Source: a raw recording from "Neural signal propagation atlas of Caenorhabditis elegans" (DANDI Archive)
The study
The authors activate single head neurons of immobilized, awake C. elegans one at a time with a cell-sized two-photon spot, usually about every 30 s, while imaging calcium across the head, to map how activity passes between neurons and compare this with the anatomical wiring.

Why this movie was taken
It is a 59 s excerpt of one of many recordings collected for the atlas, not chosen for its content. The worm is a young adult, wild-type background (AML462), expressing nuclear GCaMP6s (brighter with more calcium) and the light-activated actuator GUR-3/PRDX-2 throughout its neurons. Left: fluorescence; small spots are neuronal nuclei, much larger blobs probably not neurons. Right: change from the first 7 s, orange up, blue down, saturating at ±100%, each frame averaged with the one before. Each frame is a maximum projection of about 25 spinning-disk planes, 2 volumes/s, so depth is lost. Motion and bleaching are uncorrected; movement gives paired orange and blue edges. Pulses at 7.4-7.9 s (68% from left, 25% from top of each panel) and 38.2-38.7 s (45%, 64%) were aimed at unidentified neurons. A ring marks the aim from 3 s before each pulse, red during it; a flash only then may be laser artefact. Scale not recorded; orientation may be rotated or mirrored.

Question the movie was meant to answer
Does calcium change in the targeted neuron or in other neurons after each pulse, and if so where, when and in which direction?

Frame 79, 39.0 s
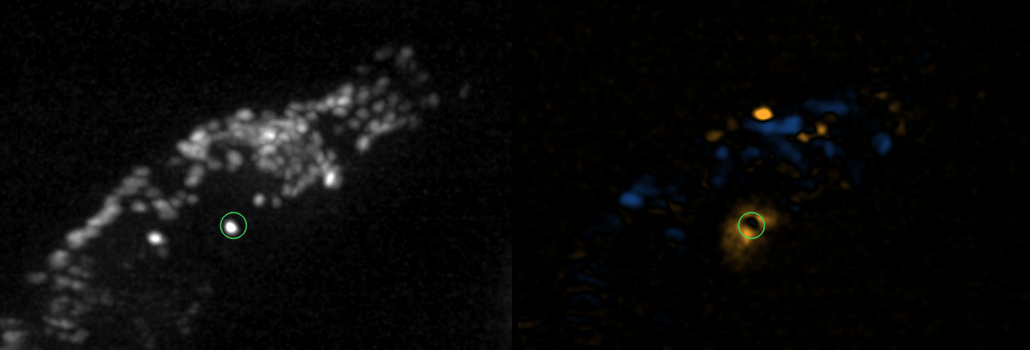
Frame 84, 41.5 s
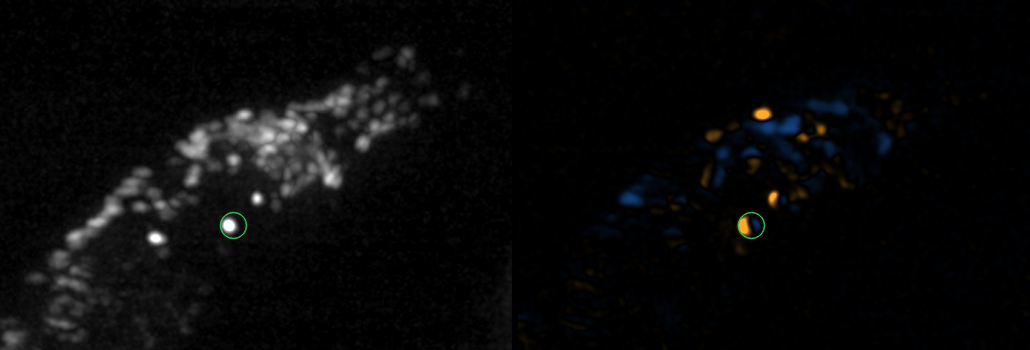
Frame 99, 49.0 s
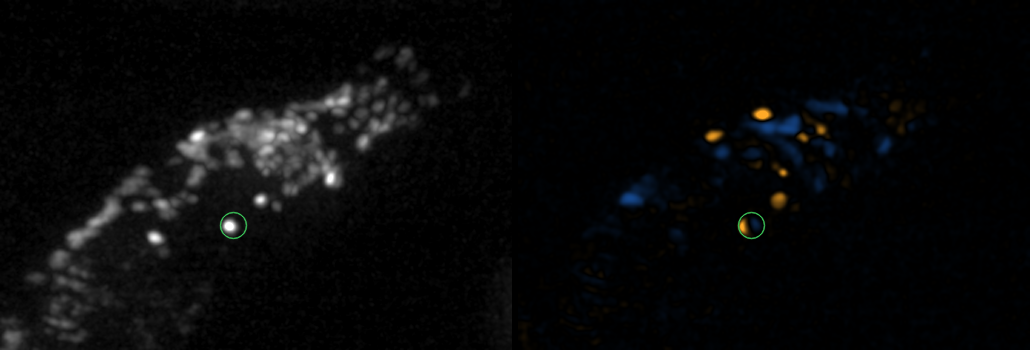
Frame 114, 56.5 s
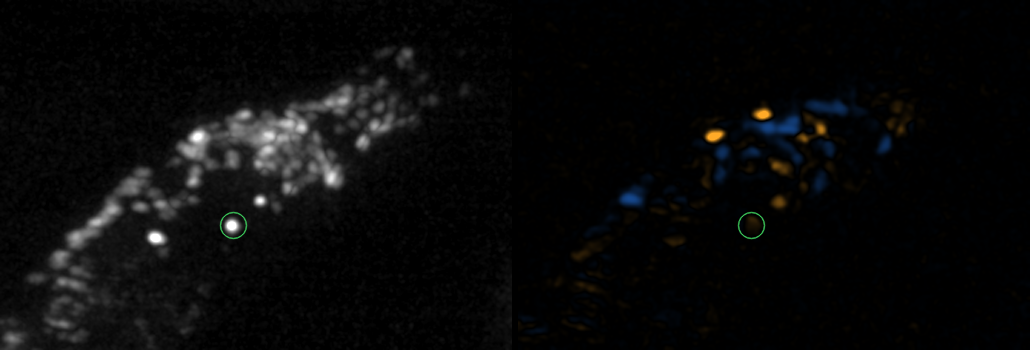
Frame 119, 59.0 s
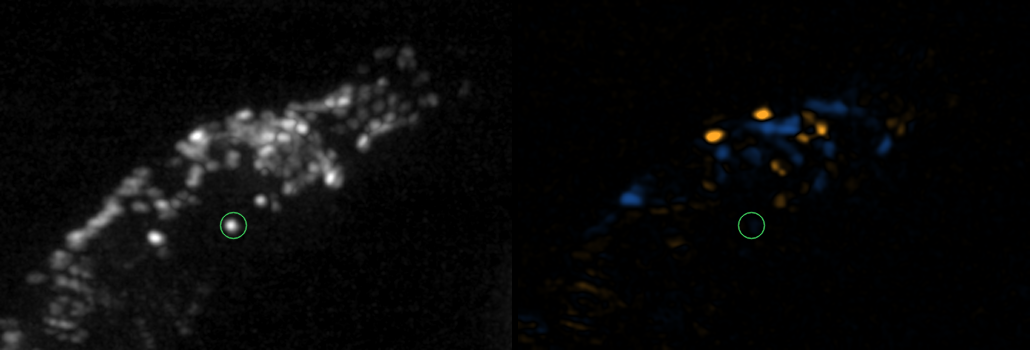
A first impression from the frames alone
Target and small neighbour brighten one after the other following the second pulse. Seen: after the laser haze goes, the target is brighter as well as shifted (about one and a half times baseline near 42 s by my notes). The small neuron becomes an even, whole-nucleus increase by 43.5 s, stays high to about 52 s and fades, while the other isolated nucleus shows no matching gain. Knowledge: nuclear GCaMP6s lags the electrical event, so a neighbour that plateaus after the target is compatible with signal passing between them. Inference: direct or gap-junction excitation, a shared spontaneous event, or stray activation of the neighbour are all possible. Both cells move, and this is one trial.

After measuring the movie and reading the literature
Pulsed cell brightens, neighbour follows, both jerk together
In one trial in one worm, a half-second laser pulse on an isolated nerve cell was followed by brightening of that cell, then of a small cell nearby for about ten seconds, while both jerked together in a way that may mean the feeding organ was set moving.

The tests that would settle the cause could not be run: repeat pulses, identities, the calcium-insensitive channel and 3D tracking. This is one pulse in one worm.

What is seen matches the first reader's observation. After the pulse at 38.2-38.7 s the target brightens by about 40-50%, and the small neighbour roughly doubles, peaks at 43-52 s and falls back. The target's size of response is approximate because the display clips it. Divided by the flat control nucleus, both cells step up more at the pulse than in any of 47 earlier, overlapping windows. The neighbour's half-rise is later by about 4 s (1.0-6.2). Its onset is later with the control-normalised traces (1.6-3.6 s), but the raw traces do not settle it (-0.5 to 2.4 s).

The first reader did not follow up the movement. Both cells jerk about twice as much after the pulse, ranks 4 and 1 of 103 nuclei. No earlier window, of 39 overlapping ones, has both cells increasing as much. They move together, before as well as during the burst (0.65 and 0.69), unlike the control nucleus. This suggests they ride on one organ. From their position behind the nerve ring I infer the pharynx, and perhaps a pumping bout. This part is weaker than my first draft said: 11 of 103 nuclei also moved more, one version of the measurement gave the target only 1.24, and brightness changes can mimic motion.

Movement does not explain the neighbour's brightening. Its width is steady, its brightness does not follow its jitter, and it remains bright after the jerking stops.

A direct signal from target to neighbour is therefore possible but not shown. Recruitment through pharyngeal movement fits as well. Coincidence is not excluded, since 5 of 107 spots rose by more than 0.3, one of which had begun before the pulse. Stray activation is less likely given weak haze and a late peak, yet some near neighbour also rose in 4 of 7 pulses in other movies.

The nearest known result is in the source paper, whose Supplementary Video 1 caption says that stimulating neuron M1 contracts the pharynx. Sando et al. proposed that M1 may drive pumping through other pharyngeal neurons. What may be new is only the delayed, prolonged calcium rise in a second cell, once. No other movie opened has a comparable target, so repetition is untested. The finding is a useful lead for checking in the full recording, not a demonstrated connection.

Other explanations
1. Indirect recruitment by pumping: stretch feedback or shared pharyngeal drive, about 30%. For: movement starts at about 39 s, before the neighbour's half-rise. Against: 9 pre-pulse frames with single jerks were followed by neighbour levels of only 1.06-1.23; these were not bouts.
2. Coincident spontaneous or wider network event, about 20%. For: other ganglion spots rise then, one starting before the pulse; (244,114) switched on around 29 s without a pulse. Against: steps of both cells exceed 47 of 47 earlier windows (overlapping).
3. Stray activation of the neighbour, about 15%. For: haze spreads over tissue round the target; nearby cells also rose in 4 of 7 pulses elsewhere. Against: little haze at the neighbour, about 37 display px away; later peak; paper describes a cell-sized spot and most close neighbours silent.
4. Laser or peroxide acting on muscle or endogenous light sensors, moving the pharynx without the target neuron, about 15%. Untested.
5. Motion or focus artefact: about 5% for the neighbour's gain, about 15% for part of the target's. Against: spot width steady, neighbour brightness unrelated to its jitter (r -0.10 before, 0.08 during). Depth shifts remain untested. Conversely, brightness changes may bias the motion measure.
Rivals overlap and do not sum to one.

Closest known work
PMC10632145 (opened) is the nearest: same preparation, and its video caption reports one pharyngeal neuron's stimulation moving the pharynx. Left as new: only a second nearby cell's delayed, prolonged calcium rise alongside such movement, n = 1 trial, cells unidentified.
PMC8331187, Sando 2021 (opened): optogenetic M1 activation can cause spitting (25% of animals); states that eight pharyngeal classes receive M1 input and proposes, as one of two models, that M1 drives pumping through other neurons. Differs: I found no downstream neuron's calcium after M1 stimulation in the passages read.
PMC4791602 (opened): nervous-system control of pumping; no such pair found. PMC8989417 (opened): pharyngeal neuron markers, no usable position map. PMC11228852, TWISP (opened): only reference-list hits. PMC4546535: attempted, unavailable. PMC9521893: seen in search only.

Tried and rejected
Raw core trace of target: clipped, replaced by censored fit. 'Exceeds all earlier windows' as evidence of a special burst: withdrawn, since 12-22 of 103 cells do so at sham times. 'Only these two cells move': withdrawn, 11 of 103 exceed 1.5-fold. Dim cell beside the neighbour (jitter 2.55): not used, tracker slips. (233,162) as a responder: not used, tracker jumps between cells. Second motion case in rec_16073288: rejected on viewing. Neighbour rise at pulse 1: begins around or before 7 s, unattributed. Naming the cells M1, I5, M5 or I6: not possible from this projection. Searches in checks gave nothing closer.
Processing check: the maximum projection hides depth and could turn a depth shift into motion, merge cells or mix their signals; both cells are laterally isolated, which limits merging. The right panel averages two frames and blurs timing, so all measurements used the left panel. Left-panel smoothing and 0.5 s sampling limit onset timing and cannot resolve single pumps. No repeated frames. The excerpt ends before another pulse, so repeats are lost. None of these readily makes a doubling that lasts ten seconds in one isolated nucleus.

